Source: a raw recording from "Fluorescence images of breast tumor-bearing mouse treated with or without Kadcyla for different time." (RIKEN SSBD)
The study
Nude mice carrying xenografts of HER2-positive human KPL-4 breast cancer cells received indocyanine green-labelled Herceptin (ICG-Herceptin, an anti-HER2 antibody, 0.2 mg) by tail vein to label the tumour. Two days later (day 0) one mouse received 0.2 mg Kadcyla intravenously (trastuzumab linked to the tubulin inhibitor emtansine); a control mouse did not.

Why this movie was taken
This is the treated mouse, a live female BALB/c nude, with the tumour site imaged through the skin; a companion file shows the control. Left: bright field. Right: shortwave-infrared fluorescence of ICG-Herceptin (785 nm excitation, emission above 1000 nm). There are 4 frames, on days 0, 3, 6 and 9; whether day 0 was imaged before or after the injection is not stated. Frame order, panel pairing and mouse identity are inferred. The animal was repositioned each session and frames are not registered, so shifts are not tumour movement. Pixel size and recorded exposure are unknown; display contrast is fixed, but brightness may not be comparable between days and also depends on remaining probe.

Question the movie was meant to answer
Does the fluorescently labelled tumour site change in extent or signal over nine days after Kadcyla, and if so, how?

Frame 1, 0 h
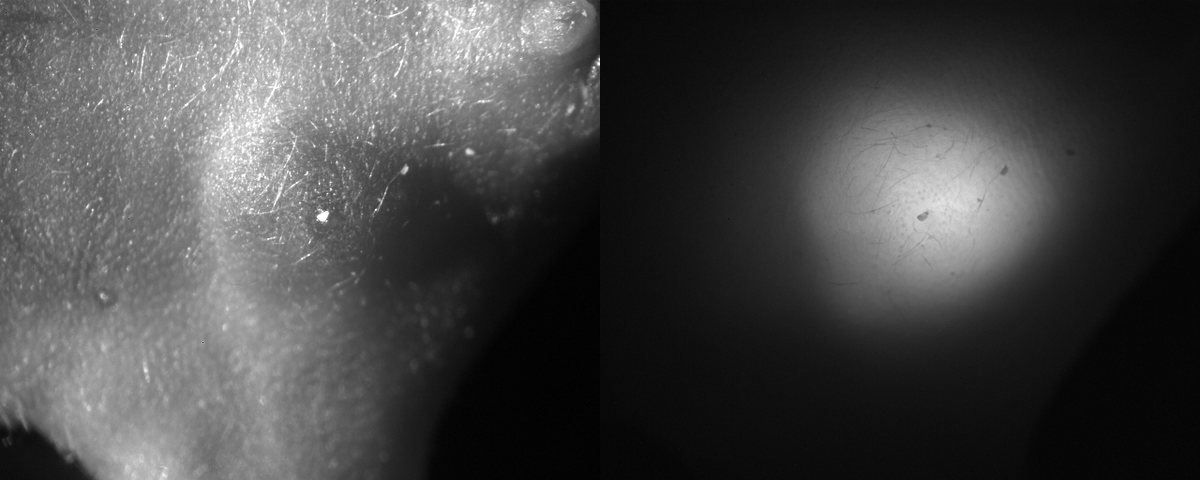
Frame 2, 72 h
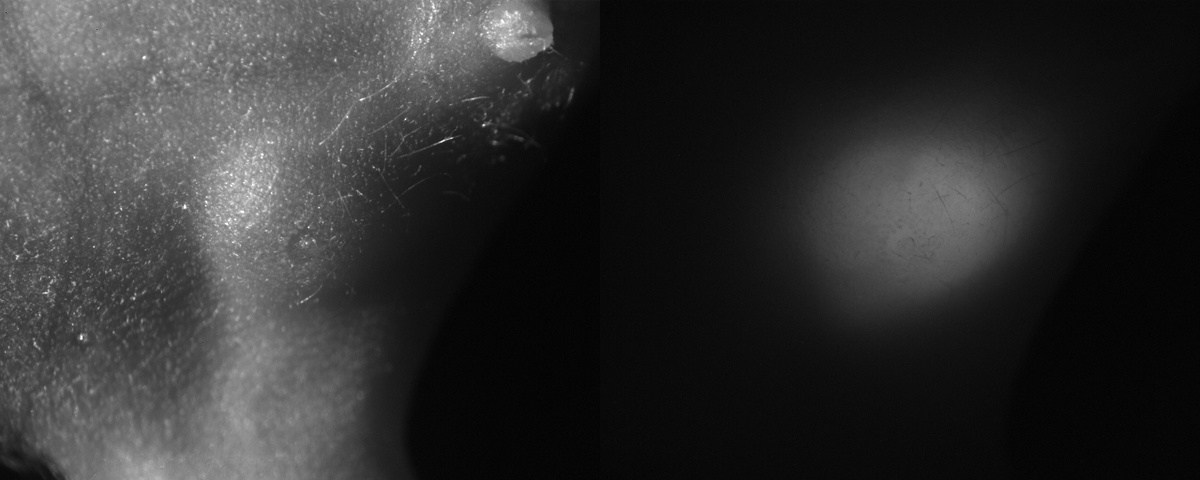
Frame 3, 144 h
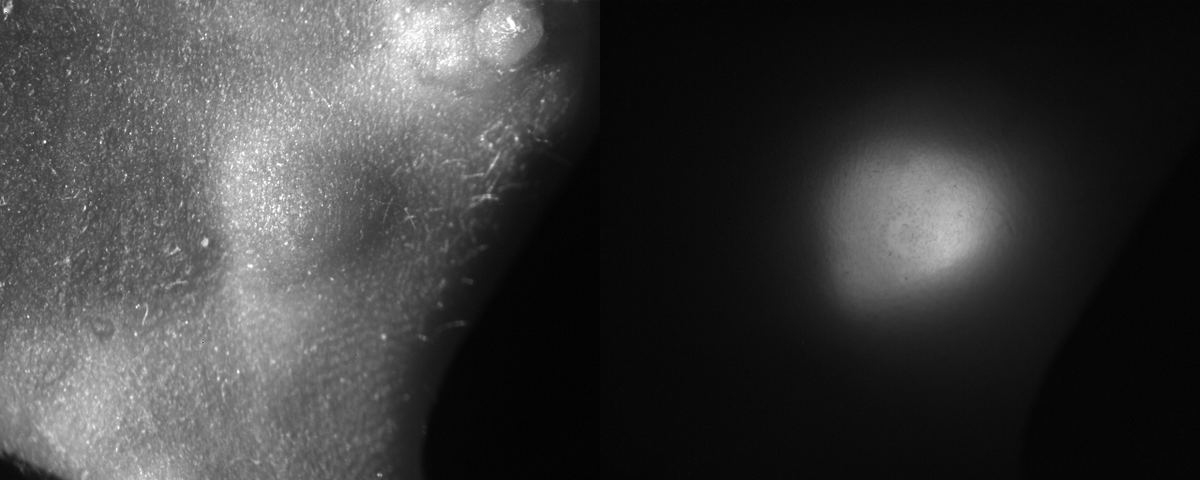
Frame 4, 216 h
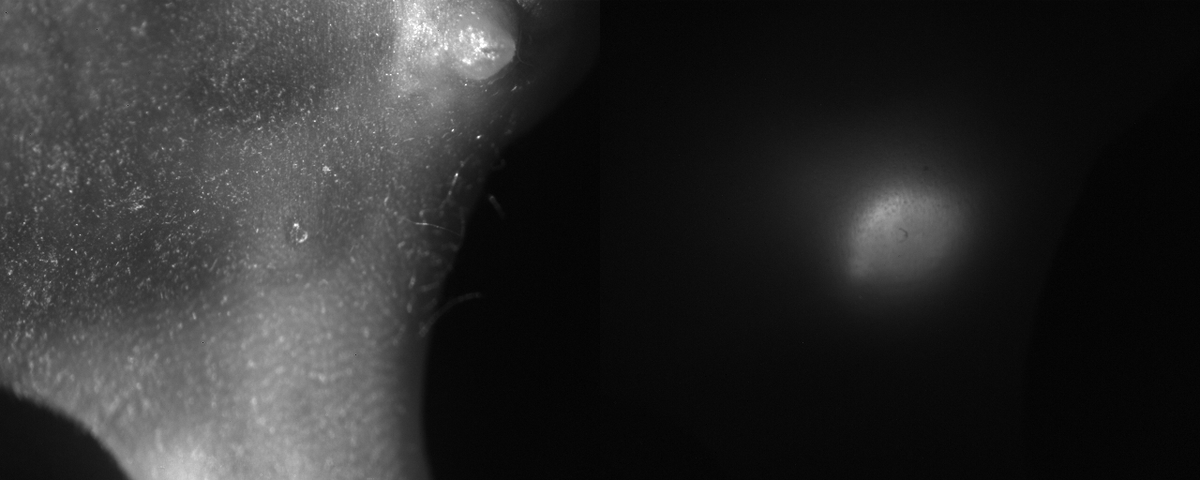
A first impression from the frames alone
The tumour seems to lose probe in three modes: dimming without contraction, contraction without loss, then both. The frames show a different change in each interval. From 0 to 72 h the peak roughly halves while the half-peak area falls only about 9%. From 72 to 144 h the area falls about 28% while the peak rises about 1.6-fold. From 144 to 216 h the area drops to about 40% and the peak falls by about a fifth. Multiplying peak by area from the earlier notes gives a rough signal index of about 1, 0.46, 0.5 and 0.17. By inference, the tumour first loses unbound or poorly retained probe (and possibly some through cell death), then draws similar remaining dye into a smaller mass, and then exports dye as tissue is cleared. This sequence would separate antibody washout from tissue removal, which outline or brightness alone cannot do. Unknown exposure is the main weakness.

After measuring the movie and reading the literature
Treated tumour glow dims, then shrinks
In the one drug-treated mouse, the glow of a dye-labelled breast tumour roughly halved by day 3 with little change in outline and then shrank by day 9, but the apparent rebound on day 6 may come from uneven lighting or posture, so three separate ways of losing dye are not shown.

What is missing comes first. A three-mode claim needs a fluorescence standard, an independent volume, an unlabelled-Herceptin arm and more treated mice. None is in the dataset. There is 1 treated mouse, 4 sessions and 1 control.

The first reader's numbers are there. Treated peak runs 1, 0.53, 0.85, 0.65 and half-peak area 1, 0.90, 0.64, 0.28; their product is 1, 0.48, 0.55, 0.18, and direct integration agrees. Saturation, floor clipping and resizing do not produce this.

The test I had not run came out against the sequence. The treated mouse's bright-field brightness runs 1, 0.72, 0.95, 0.72, in step with peak fluorescence. Scaling total fluorescence by bright field, in three ways, leaves a decline by day 3 to 0.59-0.65, then 0.50-0.61, then 0.31-0.40. The day-6 rebound is gone in two and +3% in one. The lamp is not the laser, so this does not correct the data, but it shows the rebound is not secure. It is close to the reader's own refuting result.

What survives is narrower. Treated signal falls more than the control's at day 3 and day 9 with every scaling tried. The control total is 1, 0.82, 0.87, 0.83 and its half-peak area 1, 0.90, 0.98, 1.27 (clipped on days 0-6). Treated area contracts in both later intervals at 5 of 5 thresholds. From day 0 to 3 the treated area has no consistent change, and the day-3 frame fits a dimmer, unblurred day-0 frame (R2 0.970).

Other results cut against the modes. The 10% early area fall and the x0.76 last peak fall occur in the control too. Washout of unbound probe should act in both mice, but the control loses 10-18%. A halved exposure is unlikely: stated 30 s, day-3/day-0 sensor-pattern ratio 1.02; but that pattern varies up to 28% across control frames, so it is not a precise clock.

Cause is untested. Cell death with probe loss, chase by Kadcyla's own trastuzumab, and optics all remain. The chase idea is inference, at 10% for the novel case.

The nearest paper opened is the source, PMC9055667: about 5 to 2 mm shrinkage and control growth, with the images used as a size measure and ICG called stable over a month. Fig. S8 was unavailable. What is left as new is small: in one mouse, brightness fell before the outline clearly did.

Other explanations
1. Session optics (laser delivery, lighting, posture) make the day-3 dip and day-6 rebound. For: treated bright field tracks peak fluorescence, and scaling removes or nearly removes the rebound. Against: the lamp is not the laser, 31-41% early loss remains, control scaled the same way stays near or above its start (0.90-1.26 on day 3). About 50% as main cause of the rebound; about 30% as main cause of the whole day-3 loss. It does not explain day 9.

2. Exposure change. For: no metadata; fixed-pattern strength varies up to 28% across control frames. Against: stated 30 s, day-3/day-0 pattern ratio 1.02. About 7% for a halving.

3. Washout of free probe alone. For: far skin dims in both mice from day 0 to 3 (treated 7.2 to 3.6, control 11.2 to 4.4), although this includes scattered tumour light. Against: control tumour loses only 10-18%. About 10%.

4. Unlabelled antibody chase. Kadcyla contains trastuzumab, the label's own antibody. For: only the treated mouse got it; dimming with little contraction. Against: no naked-antibody arm, label already bound 2 days, early dimming partly optical. About 12%.

5. Greater tissue depth on day 3. Against: no added blur is needed, and edges are sharper relative to peak than on day 0 (0.0112 vs 0.0089; a check, ragged outlines). About 5%.

6. Dequenching on day 6. For: ICG-trastuzumab dequenches about 50-fold in detergent. Against: the rebound may not be real. About 8%.

Rivals overlap and do not sum to 100.

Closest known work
Nearest: PMC9055667 (opened, passages), the source. Same frames, shrinkage and control growth. Left over: the signal falls before a consistent contraction in this one mouse, while the paper treats the label as a stable size measure.

PMC9257772 (opened, passages): KPL-4 with Kadcyla, 9 to 3 mm by day 9, tumour labelling by ICG-annexin V given on day 3. Same shrinkage with early apoptosis; different probe, no pre-labelled HER2 signal.

PMC3446396 (opened, passages): ICG-trastuzumab quenched, about 50-fold dequenching in detergent. Same kind of probe; no therapy course.

PMC9324044 (opened, passages): 89Zr-pertuzumab uptake falls after HSP90 inhibition with HER2 loss, not after trastuzumab. Different drug, tracer and tumour.

PMC8895951 and PMC13687061 (not opened; search abstracts only): competition for trastuzumab binding and ADC distribution. Leads only.

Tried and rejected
- My first version argued that bright field was equally low on day 9 'without the same dip'. Withdrawn: peak also falls on day 9, and bright field tracks treated peak in all 4 frames.
- My first version called the dark pattern constant. Narrowed: it rises 12% over the treated frames and varies 28% in the control. Its simulated halving reuses the estimated pattern and tests only the estimator.
- My first version said a rising total cannot come from dye loss and offered dequenching. Weakened, because the rise is not robust.
- Photon-transfer gain check: texture dominates. Raw fixed-pattern correlation: uniform 0.30, mostly shared with bright field.
- Gradient outline: ragged on treated day 0, wrong on control day 6.
- Far skin as standard: contains scattered tumour light. It also rises from day 6 to 9 in both mice (treated 2.0 to 3.5, control 5.1 to 9.4), against simple monotonic washout.
- Blur fit: reverse fits prefer 32 px blur for every treated step, i.e. later frames are more compact or sharper; focus and size are not separated.
- Treated/control division by day: x0.58, x1.13, x0.53, indicative only.
- Searches for chase after T-DM1 and dimming before shrinkage: no direct match among returned titles and openings.

